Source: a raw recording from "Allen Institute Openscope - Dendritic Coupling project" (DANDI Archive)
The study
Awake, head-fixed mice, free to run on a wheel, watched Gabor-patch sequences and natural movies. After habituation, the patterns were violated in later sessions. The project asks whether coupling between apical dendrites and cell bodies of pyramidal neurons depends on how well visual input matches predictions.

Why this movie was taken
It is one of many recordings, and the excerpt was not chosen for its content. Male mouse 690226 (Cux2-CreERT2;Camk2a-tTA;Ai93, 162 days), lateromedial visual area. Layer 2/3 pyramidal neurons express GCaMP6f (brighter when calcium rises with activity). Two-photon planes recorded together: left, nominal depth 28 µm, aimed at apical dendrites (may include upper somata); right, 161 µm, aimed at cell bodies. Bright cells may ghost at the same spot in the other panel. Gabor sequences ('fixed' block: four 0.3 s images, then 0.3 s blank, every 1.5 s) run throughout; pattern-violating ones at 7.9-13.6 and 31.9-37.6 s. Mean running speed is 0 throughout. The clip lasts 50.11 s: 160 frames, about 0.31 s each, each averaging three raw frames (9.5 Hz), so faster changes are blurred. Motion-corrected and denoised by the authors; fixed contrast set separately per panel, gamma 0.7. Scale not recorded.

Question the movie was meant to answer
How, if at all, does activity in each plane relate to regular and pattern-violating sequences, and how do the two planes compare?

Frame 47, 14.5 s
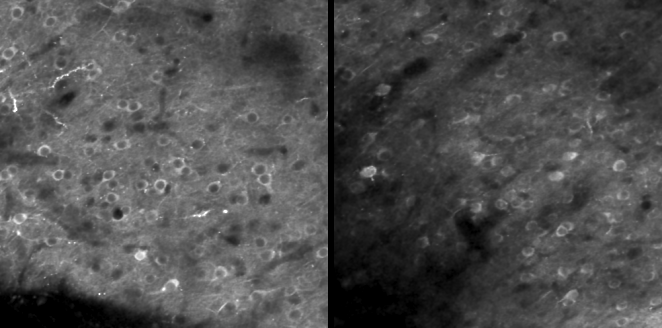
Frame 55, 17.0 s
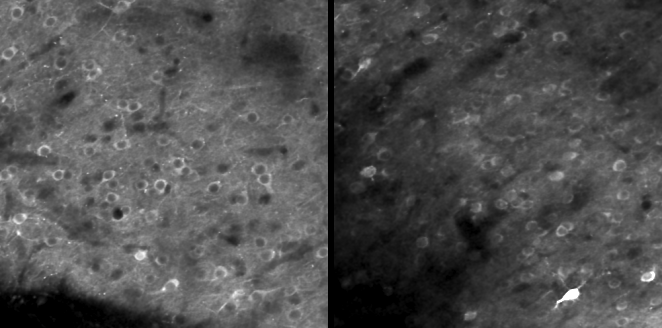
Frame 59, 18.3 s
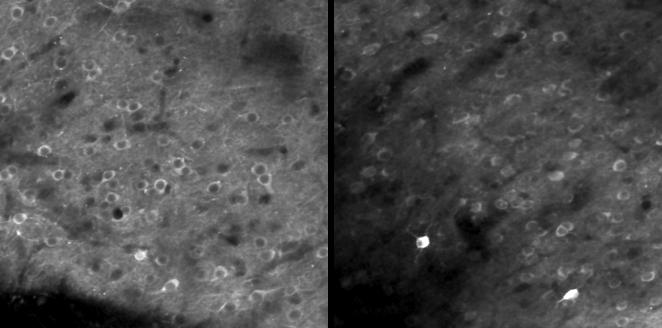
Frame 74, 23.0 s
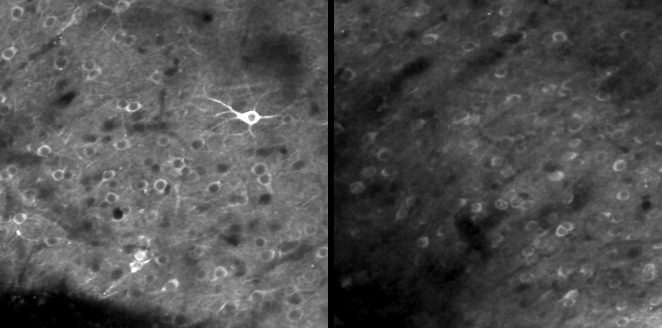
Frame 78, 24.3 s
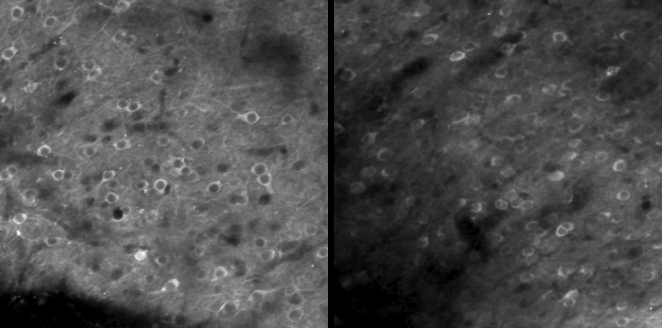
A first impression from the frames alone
A superficial segment and a distant deep branch lit together on all three clear activations. Seen in frames: both light within one 0.3 s frame at about 14.5, 38.4 and 43.5 s, and the earlier notes found neither clearly lit alone. They do not share a position, so a same-spot ghost does not explain them. Inference: the likeliest reading is one neuron with dendrites crossing both planes. Two cells sharing input is the alternative. This is the only repeatable cross-depth pairing in the clip and bears directly on dendritic coupling. Three coincidences chosen by eye from many structures could still be selection.

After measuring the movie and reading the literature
One neuron probably lights up at two depths
Two far-apart pieces of nerve-cell branch, one near the brain surface and one about 130 micrometres deeper, lit up together all three times either was clearly active, most simply because they belong to the same neuron, though nobody has traced them.

The test that would settle the claim, tracing both pieces to one cell body in a z-stack, cannot be run here; nor can the full session at 9.5 Hz. What follows is activity evidence from three events.

A beaded segment in the upper plane and a branch in the lower plane of mouse visual cortex become bright together in 3 of 3 large events, peaking at frames 47, 123 and 139 (pictures). The traces correlate at 0.94, or 0.96 with local background and clipped pixels removed. The rise fractions one frame before the peak nearly agree. Averaging three raw frames hides order below 0.3 s.

Selection was tested over 666 distant pairs of automatically found structures. Three match on every event and all involve this deep branch, so they are one case; shifted data give 0.013 on average, and local jitter gives any match in 0.4-2.8% of runs. Bleed-through at the same spot is at most about 5% of the source, and sub-pixel motion and focus are ordinary. The segment narrowly missed my strict ghost screen (0.50 against a limit of 0.50), while its neighbouring spot passed; faint bleed at the segment's own position would not light the distant branch.

The reader's statement that this is the only repeated cross-depth pairing is wrong. Other families share two events, and 31 such pairs exceed r 0.85 against 0.42 expected.

The likeliest explanation is one neuron with processes in both planes (inference, about 80%). In its favour, 0 of 529 pairs of soma-like structures, expected to be different cells, matched on all events, and the highest correlation was 0.67. That count alone still allows a few matches in 666 pairs. Of four small fragments that also follow the trace, two show all three events and two do not. Against it: no soma follows the trace, the deep branch fades faster in two events, and correlation outside the events is weak (0.27-0.32). Mechanism, and whether these are dendrites or axons, are untested.

In two later movies of the same mouse the branches could not be recognised. Similar screened pairs appear in 1 of 5 other movies.

Strong coupling across two planes is published for reconstructed layer 5 neurons (PMC6974354), and most dendritic transients in layer 2/3 accompany global events (PMC6821494). The record does not report this pair. What is left as new is one untraced example in LM. It is real but expected, and says nothing about pattern violations.

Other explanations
(1) Different neurons sharing input or an ensemble: about 15%. For: dense labelling; two of three soma-free structures could be anything. Against: 0 of 529 soma-like pairs match on all events, highest r 0.67 against 0.96; no general burst at these frames. Limit: 0 of 529 allows up to about 0.6% per pair (rule of three), i.e. up to about 4 in 666 pairs, so this count alone does not exclude it; and somata were nearly all in the deep plane.
(2) Axon rather than dendrite, one cell: contained in the favoured reading; identity untested.
(3) Crosstalk: under 2%. Against: different positions and shapes; same-spot response at most about 3 SD and about 5% of source. For: the segment's ghost score of 0.50 suggests faint bleed of the segment itself, but at its own position, not at the branch. The screen does catch ghosts: deep ROI (272, 132) in rec_15985613 has a same-spot match of 0.92.
(4) Motion, focus or denoising: about 1% (a check for motion and focus). Raw undenoised data were not available.
(5) Chance or selection: about 2%.

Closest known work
Nearest: PMC6974354 (opened in passages): semi-simultaneous imaging of two planes 170 um apart in reconstructed single L5 V1 neurons, high coupling between compartments, r = 0.92 between sibling tuft branches. Same: two depths, awake visual cortex, shared large transients. Differs: L5, sparse labelling, tracing; here L2/3 line, LM, dense labelling, no tracing. Left as new: only one more, untraced example in LM.
PMC6821494 (opened in passages): motor-cortex L2/3 and L5 dendrites; most dendritic transients coincide with global events. Same: expected co-activity, including L2/3 basal and apical dendrites. Differs: task, area, known single cells.
PMC12121936 (opened in passages): groups distant subcellular ROIs into one neuron by activity correlation. Same: the inference used here. Differs: hippocampal CA3 axons imaged in CA1, grouped within the imaging plane and checked against groupings inferred from remapping.
PMC10192216 (opened in passages): predecessor data; says ROIs with r > 0.8 could be merged. Differs: single-plane ROI pairs.
PMC10860604 (opened in passages): similar stimuli, compartments not from the same neurons.

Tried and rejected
Same-spot ghosting; motion and focus, whole-pixel and sub-pixel; population burst; chance among many structures by circular shifts and local jitter; cross-movie pairing of main superficial with other movies' deep traces, 0, 0, 0, 0 and 1 pairs with at least 2 events, none with at least 3. Clipping as source of the correlation: unclipped pixels give r = 0.96. Distinct cells as a common source of such matches: 0 of 529 soma-like pairs. Parent soma by seeded correlation: none found. Re-finding the branches on later days: failed. Could data preparation have made it? Three-frame averaging can make events up to 0.3 s apart look simultaneous, so exact simultaneity is not shown; it cannot place matched events in two distant places. Depth is not projected. The 50 s excerpt (480 of 37462 raw frames) leaves isolated events elsewhere in the session unexamined, so '3 of 3' may not hold session-wide. Stimulus relation not tested.

